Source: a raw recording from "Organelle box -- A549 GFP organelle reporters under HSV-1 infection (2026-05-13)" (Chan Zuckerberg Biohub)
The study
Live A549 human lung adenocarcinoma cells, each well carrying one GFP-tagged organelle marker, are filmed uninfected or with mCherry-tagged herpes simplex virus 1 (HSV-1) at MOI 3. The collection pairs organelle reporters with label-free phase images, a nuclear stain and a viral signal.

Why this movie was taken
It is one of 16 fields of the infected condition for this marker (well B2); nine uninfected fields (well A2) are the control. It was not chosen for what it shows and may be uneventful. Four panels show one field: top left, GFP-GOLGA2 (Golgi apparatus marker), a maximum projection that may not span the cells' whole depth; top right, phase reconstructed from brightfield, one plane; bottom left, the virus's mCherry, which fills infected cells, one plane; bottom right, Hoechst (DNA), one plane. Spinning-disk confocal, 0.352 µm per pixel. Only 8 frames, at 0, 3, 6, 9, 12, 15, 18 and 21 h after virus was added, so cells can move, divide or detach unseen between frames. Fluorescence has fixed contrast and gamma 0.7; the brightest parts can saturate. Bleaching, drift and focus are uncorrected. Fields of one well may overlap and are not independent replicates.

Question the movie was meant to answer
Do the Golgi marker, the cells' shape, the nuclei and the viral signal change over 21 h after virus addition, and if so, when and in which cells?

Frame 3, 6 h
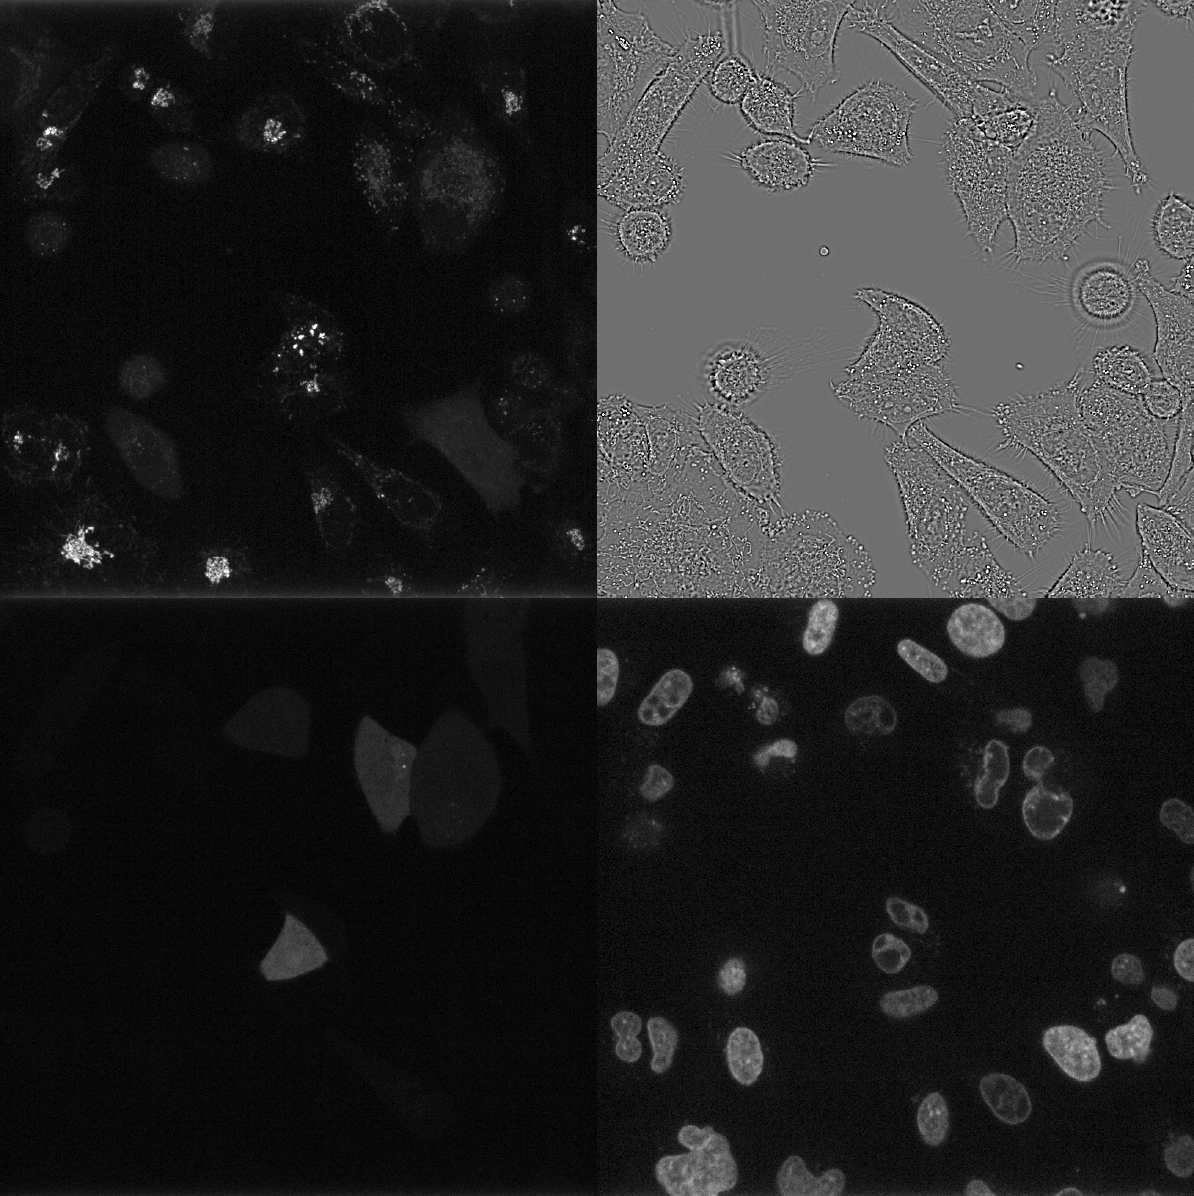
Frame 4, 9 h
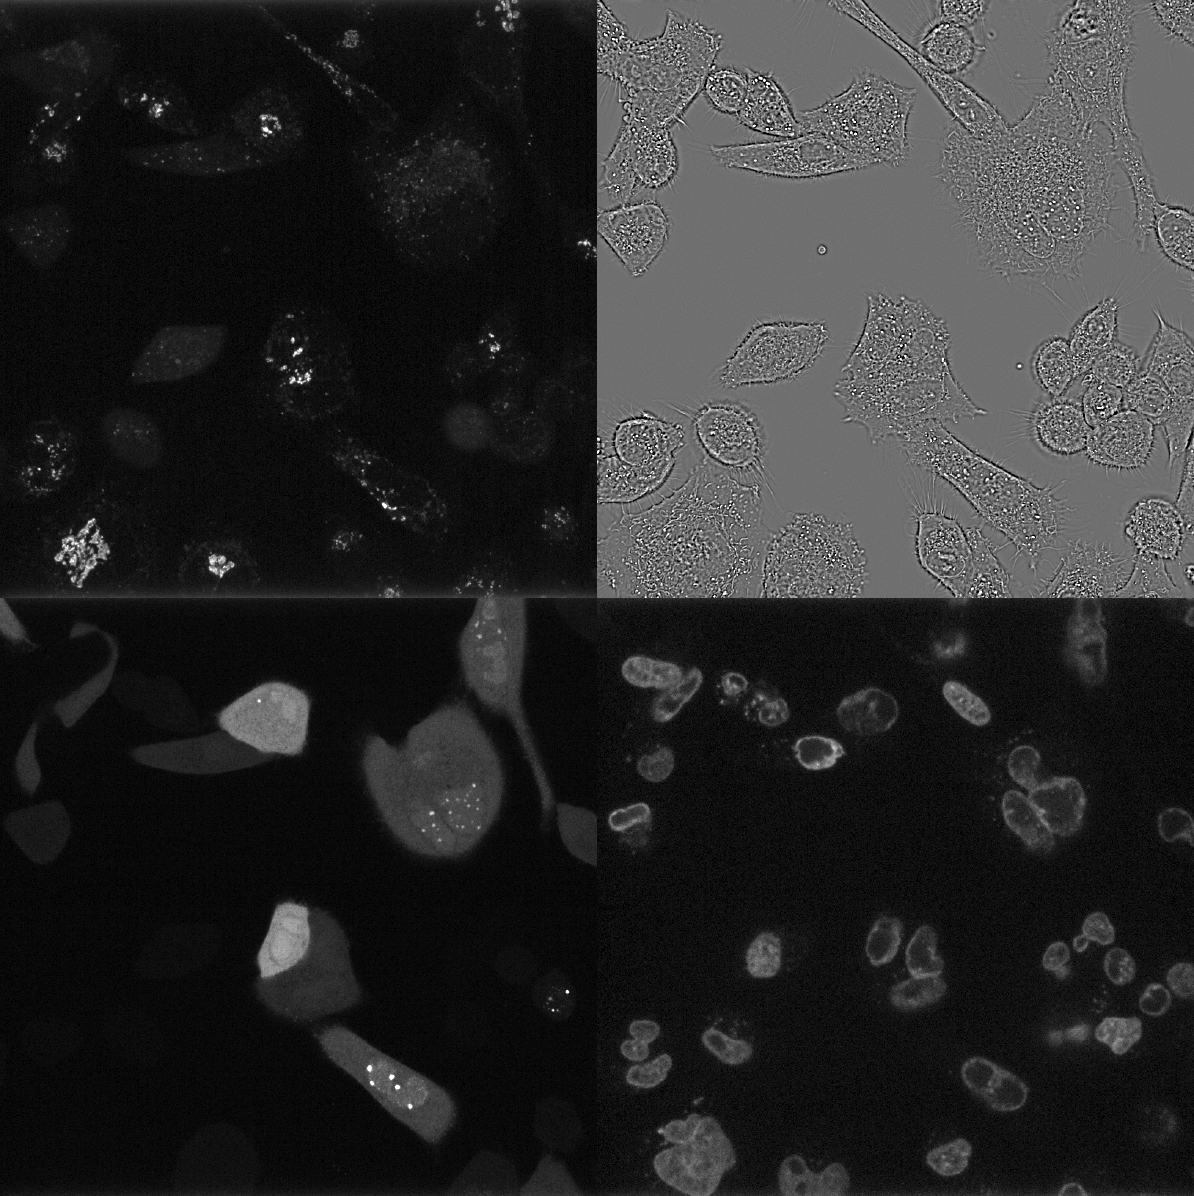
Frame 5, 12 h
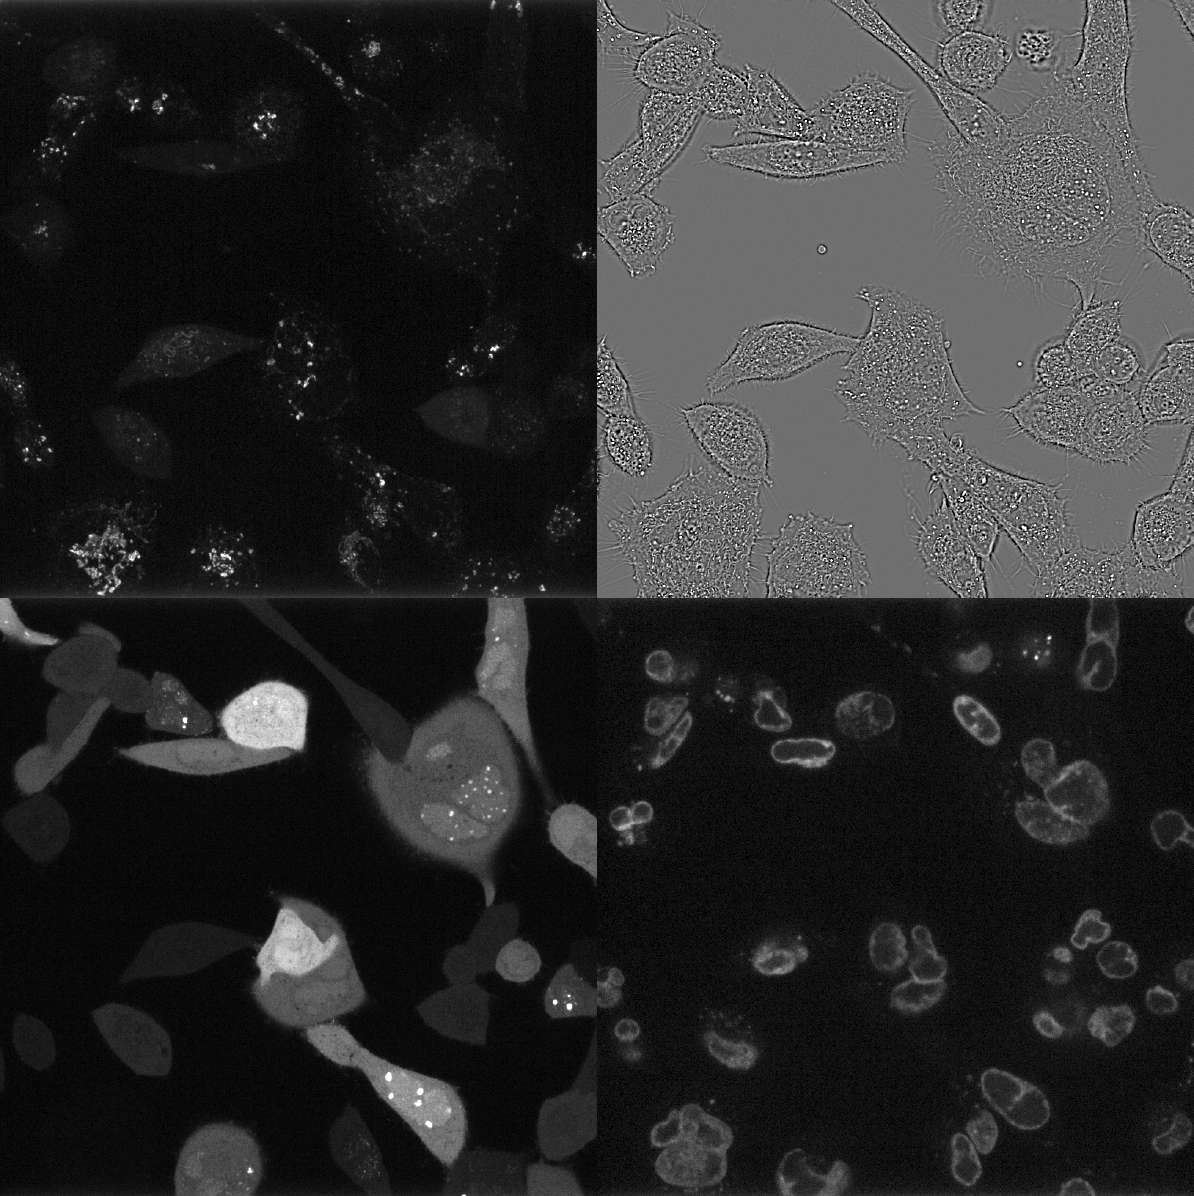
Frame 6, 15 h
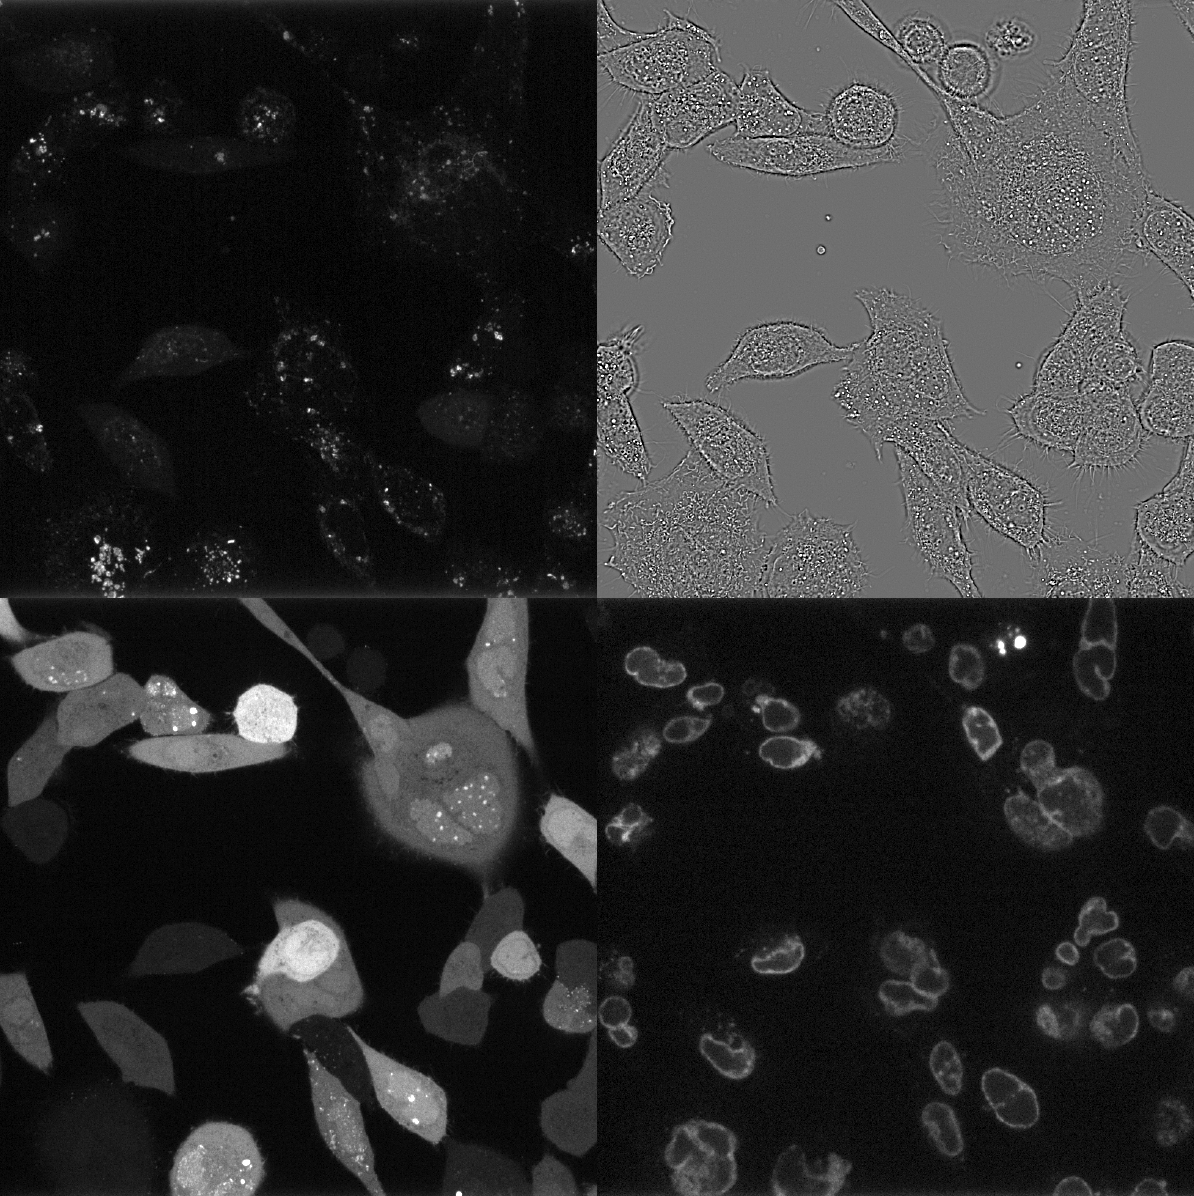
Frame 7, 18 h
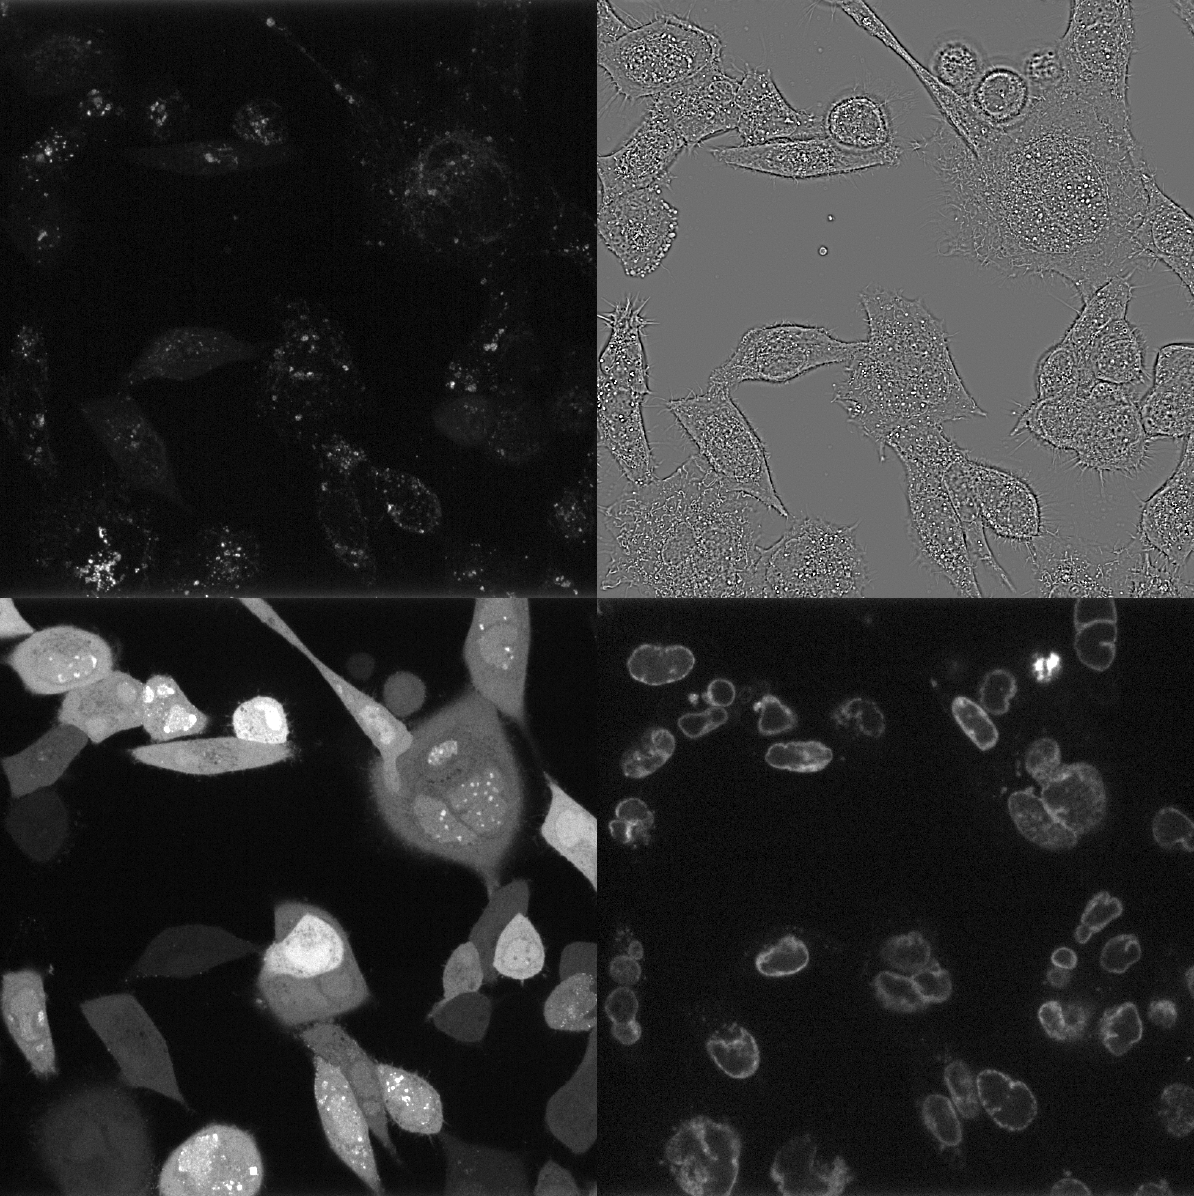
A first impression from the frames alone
The brightest infected cell stays separate from, and comes to sit within, a probable syncytium formed by its two neighbours. Seen: by 9 h the two outer cells form one evenly labelled body with touching nuclei. The brightest cell lies between or over them and keeps a sharp mCherry step to 21 h. It goes from angular at 6-9 h, through an irregular lobed shape at 12 h, to a rounded body largely bordered by the merged cell. Established: HSV-1 glycoproteins can drive fusion, and epithelial tumour cells can be internalised alive by neighbours (cell-in-cell). Inference: the earliest and strongest expresser may resist fusion, or it may be partly engulfed, which would preserve its membrane and explain both its rounding and its border. A single plane cannot separate enclosure from overlap.

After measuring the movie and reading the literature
Bright infected cell stays unfused beside fused neighbours
In one group of herpes-infected lung cancer cells, the earliest and brightest cell keeps its own edge to 21 h while its two neighbours probably fuse and come to border most of it, but some of its rim stays open, and the images cannot tell whether it is partly swallowed or simply overlapping.

The tests that would settle this, mCherry z-sections and a membrane dye, do not exist for this movie. What follows is one trio in one plane at 3 h intervals.

HSV-1-infected cells can fuse, and the mCherry fills the cytoplasm, so mixing of unequal levels reports fusion. The two outer cells carried almost no mCherry at 6 h, in unequal amounts. By 9 h they were equally bright with no step between them, and their nuclei touched. Fusion is the likely reading.

The bright cell did not mix in any of 5 frames from 9 to 21 h: it was 6.7 times brighter than the outer body at 9 h and 2.5-2.9 times from 12 h.

Does it come to sit within the fused body? In part. The share of its rim reaching background falls from 0.50 at 9 h to 0.28, 0.24 and 0.14, then 0.21 at 21 h. Some open rim remains in 5 of 5 frames, but 18 h goes against a plainly free margin: the open part is small, interrupted and blurred, so a thin covering rim is possible there. It is lobed at 12 h but afterwards no rounder than at 9 h. At 12 h its arm crosses a neighbour's narrowed nucleus. I infer overlap and indentation, about 70%; partial engulfment, about 15%, also predicts the shrinking rim. The entosis review's vacuole and rounded inner cell are not seen.

The cause is untested. Of 5 hand-chosen bright/dim contacts, 2 fused (one here by 9 h, one in B_2_6 by 15 h) and 3 did not, including this trio. Brightness therefore does not always prevent fusion, but a tendency is not excluded. I noticed the exact arrangement in 0 of 3 other infected fields of the same well. In B_2_12 a bright cell rings a dimmer one, and a dim cell cuts across a bright three-nucleus body with clean borders, so nested pictures need not follow brightness.

Could the data handling have produced it? The mCherry is one plane, not a projection or average, and 9-15 h are unsaturated, so the step is real. But one plane can make overlap look like enclosure, resizing and blur can hide a thin rim, and 3 h gaps hide how the cell got there.

The nearest opened paper, PMC5962101, reports HSV-1 syncytia under drug or mutation, with infected cells preferring infected partners. The record is silent on fusion. Only this single description is left as new.

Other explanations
1. Partial engulfment or cell-in-cell: about 15%. Decisive test (z-stack with membrane dye) cannot be run. For: about 60-68% of the rim is bordered at 12-21 h, the open rim shrinks to 0.14 at 18 h, a neighbour's nucleus is deformed. Against: open rim in 5 of 5 frames, no vacuole seen, no rounder than at 9 h; the entosis review lists a rounded inner cell, crescent outer nucleus and vacuole.

2. The brightest expresser resists fusion: about 12% as the cause here; untested. I examined 5 hand-chosen bright/dim contacts, so the count gives no rate. Against: 2 of 5 fused. In this movie 0.072 against 0.025 at 6 h became one even body by 9 h (about 0.11-0.13 over most of the scan, three nuclei); in B_2_6, 0.32-0.49 against 0.07-0.08 at 12 h became one body by 15 h. For: 3 of 5 stayed stepped to 21 h or separated: this trio, the bright cell above an elongated one in this movie, and the B_2_6 central cell beside a two-nucleus body. So brightness does not always prevent fusion, but a weaker tendency is not excluded.

3. The outer body is two unfused cells with matched expression: about 10%. For: no membrane marker, 3 h gaps, phase granules hide any boundary. Against: separate nuclei and unequal signal at 6 h, equal signal and no step after.

4. Display, saturation or focus creating the step: under 2%. The step is present with no saturated pixels at 9-15 h.

These are not exclusive.

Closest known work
Nearest opened: PMC5962101 (passages at search terms), HSV-1 fusion and PTP1B. Same: HSV-1-infected cells forming syncytia; it suggests infected cells prefer to fuse with other infected cells for salubrinal-treated wild type and gKsyn mutants, and says fusion otherwise rarely occurs. Differs: Vero and other cells, immunostaining and flow assays, drug or mutants; the passages read do not follow one unfused cell.

PMC7563411 (opened at search terms): entosis review with criteria of cell-in-cell appearance, crescent outer nucleus and vacuole. Differs: the examples read are uninfected cancer cells.

PMC8472851 (not opened; abstract): review of HSV-1 glycoproteins in fusion. PMC7948757 (not opened; abstract): dual-reporter HSV-1.

What is left as new: only the description of one unfused bright cell increasingly bordered by a two-nucleus body. Searches for cell-in-cell with HSV or syncytia returned no match; a last search was refused.

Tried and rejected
- First contour from 12 h merged the bright cell with the outer body; redone.
- Shell-based open-rim shares (about a half at 9 h, a third at 12-21 h) count shell area and overstate the open rim; replaced by ray shares. Values at 3 and 6 px are affected by blur.
- A single row profile samples one height only; rays cover the whole contour.
- Some hand-placed regions fell off the cell or near its edge (9 h 'up cyt'); not used.
- Free-edge control: the top edge of an isolated bright cell in this movie falls to background over a similar few pixels at 9 and 12 h; the B_2_6 control line stayed inside the cell and failed.
- Coarse grid for the B_2_6 pair replaced by profiles.
- Phase cannot show a boundary between the outer cells.
- Lens-shaped raised cells in uninfected wells are only suggestive without a cytoplasmic marker.
- An exhaustive census of bright/dim contacts was not done.

